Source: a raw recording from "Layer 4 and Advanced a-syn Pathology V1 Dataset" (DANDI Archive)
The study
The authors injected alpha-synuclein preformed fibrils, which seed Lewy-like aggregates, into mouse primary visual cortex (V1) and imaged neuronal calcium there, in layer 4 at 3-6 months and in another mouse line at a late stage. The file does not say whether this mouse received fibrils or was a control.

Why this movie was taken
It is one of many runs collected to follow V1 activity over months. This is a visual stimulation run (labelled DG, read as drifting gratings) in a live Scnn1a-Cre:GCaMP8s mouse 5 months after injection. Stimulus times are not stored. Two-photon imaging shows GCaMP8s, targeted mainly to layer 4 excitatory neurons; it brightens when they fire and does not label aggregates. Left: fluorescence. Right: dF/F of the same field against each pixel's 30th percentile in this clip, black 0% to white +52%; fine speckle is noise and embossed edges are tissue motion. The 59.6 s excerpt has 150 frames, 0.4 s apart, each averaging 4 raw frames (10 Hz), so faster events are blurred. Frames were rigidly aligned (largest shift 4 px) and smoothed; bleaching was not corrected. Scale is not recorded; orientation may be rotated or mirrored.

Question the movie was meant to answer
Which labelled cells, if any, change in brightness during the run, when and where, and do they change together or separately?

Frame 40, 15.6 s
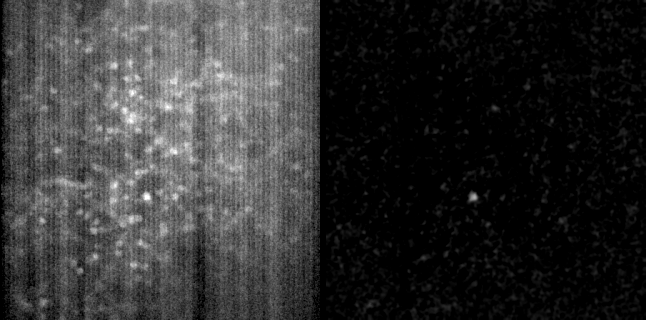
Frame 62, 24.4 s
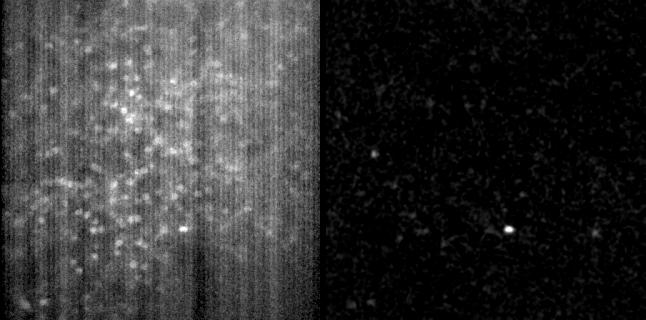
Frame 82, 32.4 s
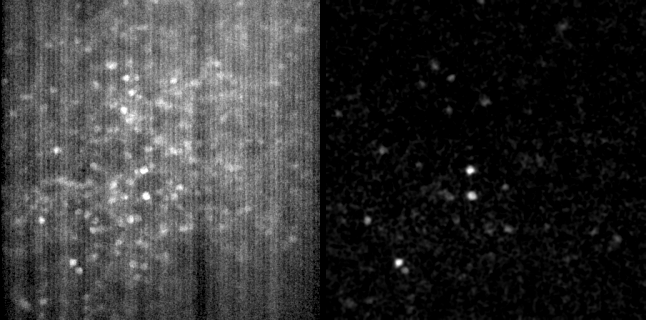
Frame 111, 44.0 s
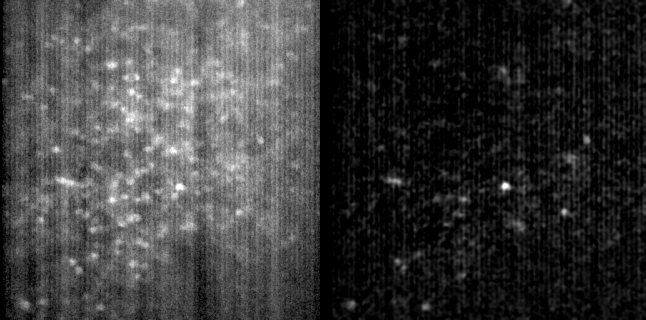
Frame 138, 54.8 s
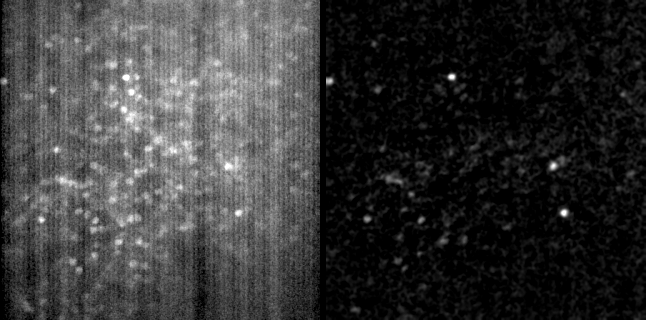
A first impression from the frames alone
Strongly responsive neurons appear as dark, soma-sized holes in lifts they do not join. Seen: when the neuropil is lifted, a few compact spots stay darker than their surroundings, and they lie on neurons that fire strongly at other times. The central neuron's site is dark at 10.0 and 49.2 s, the site of the cell below it at 49.2 s, the upper-cluster neuron's site at 22.0 s (before its later prominence), and the 4.0 s burster's site at 42.4 s. Inference: these cells may be held at or below their usual calcium level while the surrounding processes are driven, for example by inhibition evoked by a non-preferred stimulus. A plainer explanation is that a bright soma has a large baseline, or one raised by its own activity, which shrinks the same neuropil increment in dF/F. The notes describe only brightening, so selective non-participation or suppression is not covered.

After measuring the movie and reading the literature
Dark holes are active cells sitting out
When the whole field of visual cortex brightens, some otherwise active neurons look like dark holes because they are not responding at that moment and the map's reference level deepens the contrast; no cell was found falling below its own resting level, though drops of about 5% would have been missed.

Some tests this claim would need cannot be run: stimulus times are not stored, so tuning is untested, and axial motion and raw 10 Hz frames are out of reach.

The field brightens about every 4 s. In some of these lifts, neurons that fire strongly at other times look like dark, soma-sized holes. This is real at all 5 of 5 named sites, and it goes with responsiveness: 7.5% of cell-lifts fall below the cell's own 30th percentile in the responsive third, 0.6% in the unresponsive third. It is uncommon, 80 of 1,065 cell-lifts.

Why are they dark? In raw counts, two sites rose as much as their ring, two rose less and one fell. The first four need only a cell that does not fire while its surroundings do. The map adds to the effect: its zero is the 30th percentile, which a cell's own activity lifts by 5-9% at these sites. But that is a minor part. A 5th-percentile baseline removes only 1-33% of the single-frame depth, and 70 of 80 dips remain.

Suppression below rest was not found: 0 of 3,240 cell-lifts here and 0 of 17,492 in six movies. In this movie the test sees 15% drops in 96-98% of injected cases, 10% in 42-85%, and 5% in only 4-10%; it is weaker elsewhere. Falls during lifts look like decay: 19 of 119 high-starting trials fell, against 63% in random intervals. The exception worth naming is the 4.0 s burster at 42.4 s. It fell 43 counts while its ring rose 75, and changing the baseline barely alters its hole (0.99). Its corrected level was below its lowest trough by only about 1.6 errors, so small suppression is neither shown nor excluded.

Could processing have made it? Partly. The 30th-percentile map and black clipping at zero deepen the holes; in-plane motion does not explain them. Frame averaging, spatial smoothing and choice of the 60 s excerpt, which sets the percentile, could shift depth but not the raw soma-to-ring differences' existence; averaging hides fast events. Dark spots are also as common between lifts (128 in 14 frames, against 104 in 15), though that count includes noise.

The link with responsiveness recurs in 5 of 5 other movies, one of them spontaneous, so nothing here points to fibrils or to gratings; treatment is unknown. PMC5519560 (opened) already shows neuropil responding more reliably than adjacent somata. What is left is a display consequence of that, in layer 4.

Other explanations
1. Evoked suppression below resting level (about 10%). Tests came out against it: 0 of 3,240 below floor. Limits: injected 15% drops were detected in 96% (raw) or 98% (corrected), 10% drops in 42% or 85%, 5% drops in 4% or 10%; in the other five movies 15% drops were detected in 12-67% raw and 58-92% corrected. Needing to beat the lowest of 14 troughs is conservative. Silent cells cannot show suppression. For: burster at 42.4 s, corrected 531 against lowest trough 569, noise 17 (z about -1.6), and starting only 66 counts above P5, so decay is not proven there.
2. Same raw increment over a bigger soma baseline, alone (about 5%). Fits 2 of 5 sites (both 49.2 s). Fails for the other 3, and matched bright unresponsive somata seldom show it.
3. Raised P30 baseline alone (about 3%). Rejected as main cause: it removes only 1-33% of single-frame depth, and 453 of 513 responsive sub-P30 cell-lifts in 6 movies remain below their ring at P5.
4. Motion or focus (about 2%). In-plane residual at most 0.5 px at hole frames, r 0.01 and 0.08 with the lifts; axial motion cannot be tested.
5. Vessel shadowing: would dim the ring too; rings rose at all 5 sites. Not tested with a vessel marker.

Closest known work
Nearest, opened (passages): PMC5519560, mouse V1 with moving gratings; neuropil responds more reliably than adjacent somata, contamination scale 0.6. Same: neuropil driven while some somata are not. Differs: layer 2/3, OGB and GCaMP6s; the passages read do not describe dark holes. Left as new: only their appearance in a percentile map in layer 4.
PMC7092962, opened (passages): V1 down to layer 4, contamination 0.35-0.72; negative dF/F in non-responding or weakly responding cells put down to vessel shadowing. Same: apparent negative responses without suppression. Differs: vascular cause.
PMC5823956, opened (passages): neuropil subtraction can create negative transients. Differs: a processing step not used in this map.
PMC6971207, opened (passages): layer 4 Scnn1a cells, familiar gratings reduce somatic and raise neuropil responses. Differs: averaged, over days.
PMC8643497, opened (passages): alpha-synuclein fibril mice, 8th-percentile baseline; not reported in the passages read.
PMC13496207, not opened (abstract): stimulus-inhibited populations in visual and parietal cortex.

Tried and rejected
My first report called the holes mainly a baseline effect; a check contradicts that and I withdraw it. A first soma list snapped to brighter neighbours, e.g. (140,172) for the central cell; redone at exact sites. The split by starting level (0 of 1,292 low starts fall) is partly regression to the mean, so I rely on the floor test with injections and on random intervals instead. Subtracting 0.9 or 1.2 of the ring puts 1 and 7 of 3,210-3,240 cell-lifts below floor; the two dark regions I took for vessels gave 0.58 and 0.80, so I read these as over-subtraction, not proof. Candidate anti-phase site (26,305) falls in 79% of 14 lifts (median -27) and two others, (175,196) the burster in 64% and (44,302) in 57%, have negative medians; 3 of 216 cells, not tested further.

